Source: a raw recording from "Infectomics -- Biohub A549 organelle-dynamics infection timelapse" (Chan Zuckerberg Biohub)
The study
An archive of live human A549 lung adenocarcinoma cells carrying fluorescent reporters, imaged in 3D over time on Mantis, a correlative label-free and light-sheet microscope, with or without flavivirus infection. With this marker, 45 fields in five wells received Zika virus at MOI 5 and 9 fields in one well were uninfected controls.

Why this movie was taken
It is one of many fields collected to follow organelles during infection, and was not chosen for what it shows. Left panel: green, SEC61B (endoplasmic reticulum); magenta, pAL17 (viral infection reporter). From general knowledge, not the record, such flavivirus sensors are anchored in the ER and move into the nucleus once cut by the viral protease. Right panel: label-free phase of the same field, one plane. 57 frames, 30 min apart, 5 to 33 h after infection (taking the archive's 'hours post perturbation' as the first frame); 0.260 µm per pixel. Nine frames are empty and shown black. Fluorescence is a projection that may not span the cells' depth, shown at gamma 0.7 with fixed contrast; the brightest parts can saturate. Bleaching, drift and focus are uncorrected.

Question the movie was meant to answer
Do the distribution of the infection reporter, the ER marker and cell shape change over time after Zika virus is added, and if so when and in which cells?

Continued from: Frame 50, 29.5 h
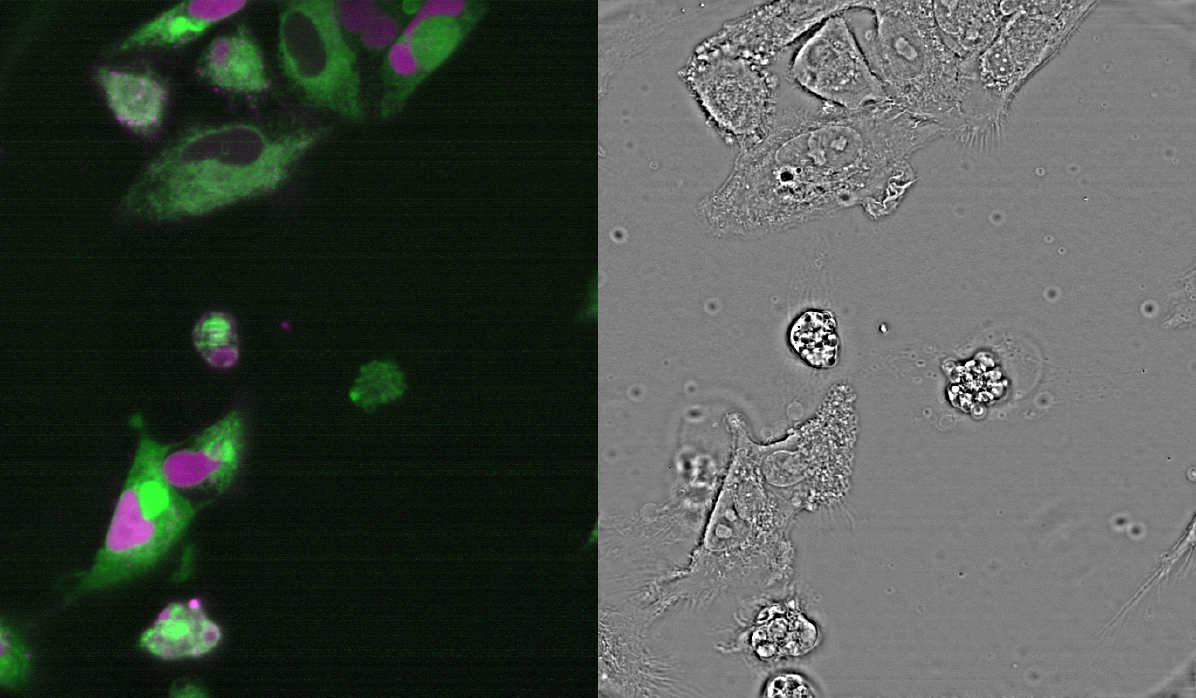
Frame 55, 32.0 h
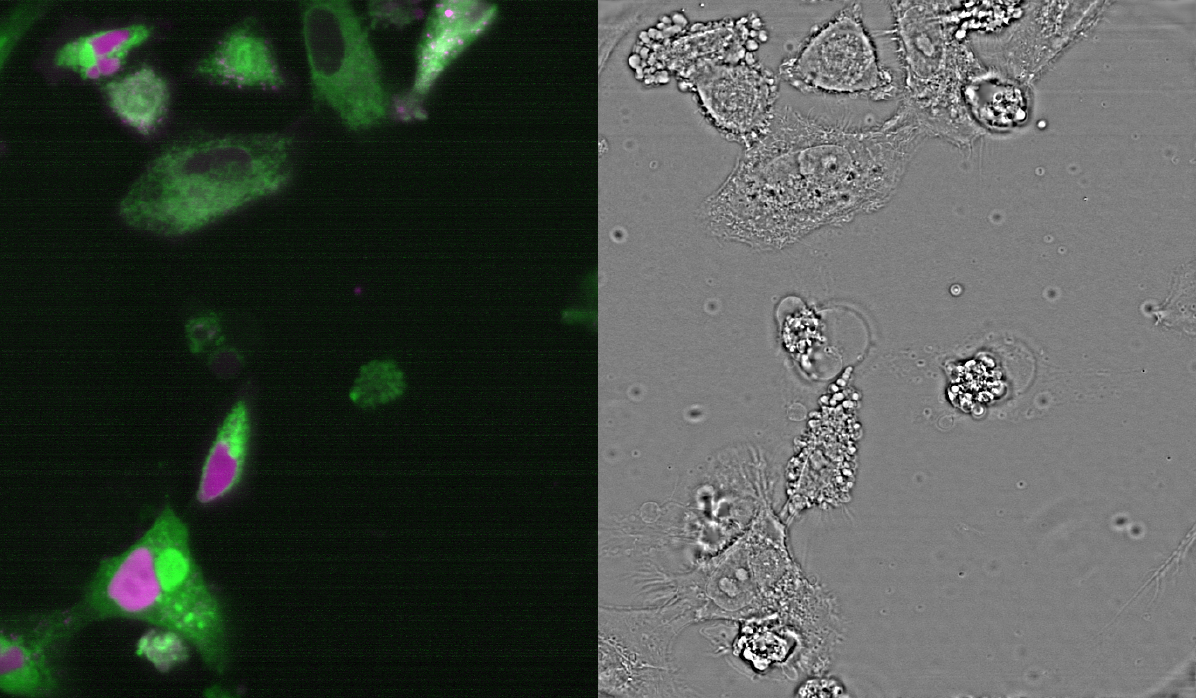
Death spreads into the upper group, and the upper daughter's ball finally loses membrane integrity. That ball keeps layered SEC61B and its sensor compartment through 31.5 h. By 32.0 h it has thrown out clear balloons and lost most of both signals, consistent with membrane rupture after apoptosis (secondary necrosis), which settles its death.

In the upper group, the sensor-rich cell with the globular ER mass collapses into blebs by 30.0 h and is a crumpled body by 31.5 h. Another sensor-rich cell blebs densely by 31.0 h, with sensor spilling around its ER, and its nuclear signal is in pieces by 32.0 h, probably early apoptosis. A third, the outer cell whose nucleus filled late, still has that nucleus at 31.0 h; by 31.5 h only blebs and SEC61B scraps remain in its place. All three had relocated sensor, and the first two dense ER, again linking these changes with death.

The lower daughter detaches, narrows and blebs, so its flattening was temporary; its nucleus keeps its sensor. The dense-mass cell survives, spreading toward the lower-edge remains and gaining ER puncta.

In the small pair, the sensor-rich patch fades by 31.5 h, weakening it as evidence of cleavage. The large dim-nucleus cell stays spread.

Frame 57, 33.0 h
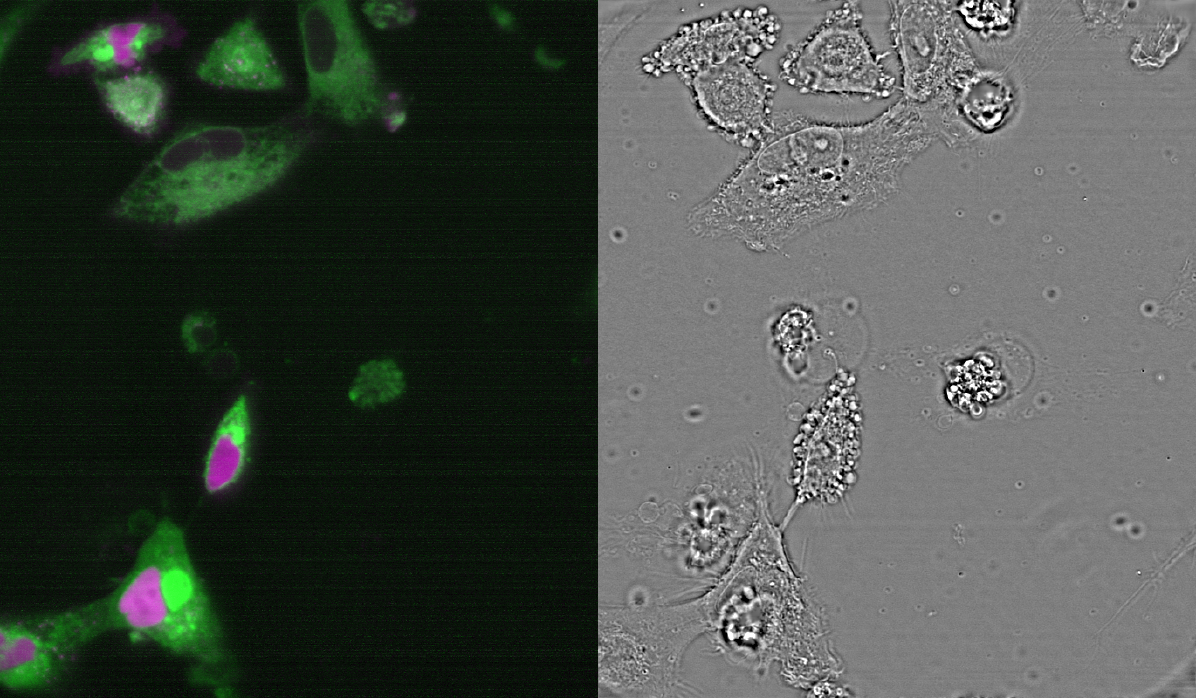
Cell loss continues in the upper group as the movie ends. In the cell with the fragmented nuclear signal, sensor spreads among the surface blebs by 32.5 h and remains there at 33.0 h, consistent with apoptosis and failing nuclear containment. A nearby spread cell with bright SEC61B and sensor puncta is intact at 32.5 h. By 33.0 h it has gone, leaving SEC61B scraps, so it probably collapsed or detached; the crumpled body close by is the earlier casualty, already present at 31.5 h.

The dense-mass cell moves its nucleus and ER mass toward the lower-edge remains, which lose their separate fluorescence by 33.0 h. Engulfment or overlap could explain this. The lower daughter still blebs on a thin tether, its nucleus full of sensor.

The large dim-nucleus cell lengthens, still spread. Over 28 h, most cells that died first moved sensor into the nucleus and then condensed their ER, while cells that kept dim nuclei kept diffuse ER and survived. Uninfected fields show neither lasting nuclear filling nor such masses, so infection is the likely driver, though no viral antigen confirms it in any one cell.

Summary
These A549 cells move, divide, relocate the sensor, reorganise their ER and die asynchronously. SEC61B marks ER membrane. pAL17 probably reports viral protease by releasing a nuclear fragment.

At 5 h every followed nucleus holds less sensor than its cytoplasm. From 7-8 h sensor accumulates in the nuclei of the spindle cell, the elongated cell and its neighbour, from about 9.5-11 h in other lower-cluster cells, and from about 16 h in an outer upper cell. Cytoplasmic signal falls meanwhile, so the nucleus-to-cytoplasm ratio climbs from about 0.5 to 2-3 by 14 h and to 4-7 later. The compact pair's nuclei only dim, and their ER stays diffuse.

Dense juxtanuclear SEC61B masses appear from 13-14 h in cells with filled nuclei, persist for hours and indent nuclei. Probable deaths follow: the spindle cell at 15 h, a lower-cluster cell at 19.5 h, the upper daughter from 25 h (ruptured by 32 h), two lower cells around 27.5 h, and upper-group cells from 30 h. The elongated cell still divided at 15-16 h, and a dense-mass cell survives to 33 h.

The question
Largely answered. All three readouts change, but not in every cell, and mostly in one order: nuclear sensor from 7-11 h (later in one upper cell), ER masses from 13-14 h, lasting shape collapse from 15 h onward. The spindle cell died without a clear lasting mass. The dim-nucleus pair and the small pair keep mostly cytoplasmic sensor and survive, as uninfected or resistant cells might.

In two uninfected fields the nuclear ratio stays near 0.5 from 5 to 33 h with no comparable filling or ER masses, and cells become crowded with few deaths; a second infected well repeats the filling and masses. Bleaching would lower nuclear signal, and thickness or focus would move both compartments. Infection with protease activity is therefore the likely cause. A similar reporter entered nuclei from about 8 h in dengue infection (PMC9640912). No viral antigen is shown, so the infection state of single cells is inferred; the brightest nuclei approach saturation.

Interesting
1. ER masses dent, cap or lobe nuclei that keep their sensor (18.5-33 h), and one is ring-shaped with a dark core. They may be replication compartments, which in other cells are toroidal and enclose the centrosome (PMC13517270), or SEC61B-induced stacked ER. The indentation is clear, but its cause is uncertain. Double-stranded RNA and centrosome staining, and uninfected cells matched for SEC61B level, would distinguish them.

2. The dividing elongated cell releases its nuclear sensor at 15 h and its daughters refill by 16.5 h. This probably reflects re-import of an existing cleaved pool, so nuclear signal may record past cleavage. I am fairly confident of the release and refilling. A protease inhibitor added before mitosis, or an uncleavable sensor, would test the source.

3. Dense blebbing and rounding often reverse. The small pair, slow to readhere after division, and the lower daughter recover repeatedly, while other cells fragment. Adhesion stress may therefore be separable from commitment to death. The reversibility is clear, the mechanism a guess. A live caspase reporter, a membrane-integrity dye and ROCK inhibition, compared with uninfected fields, would test it.

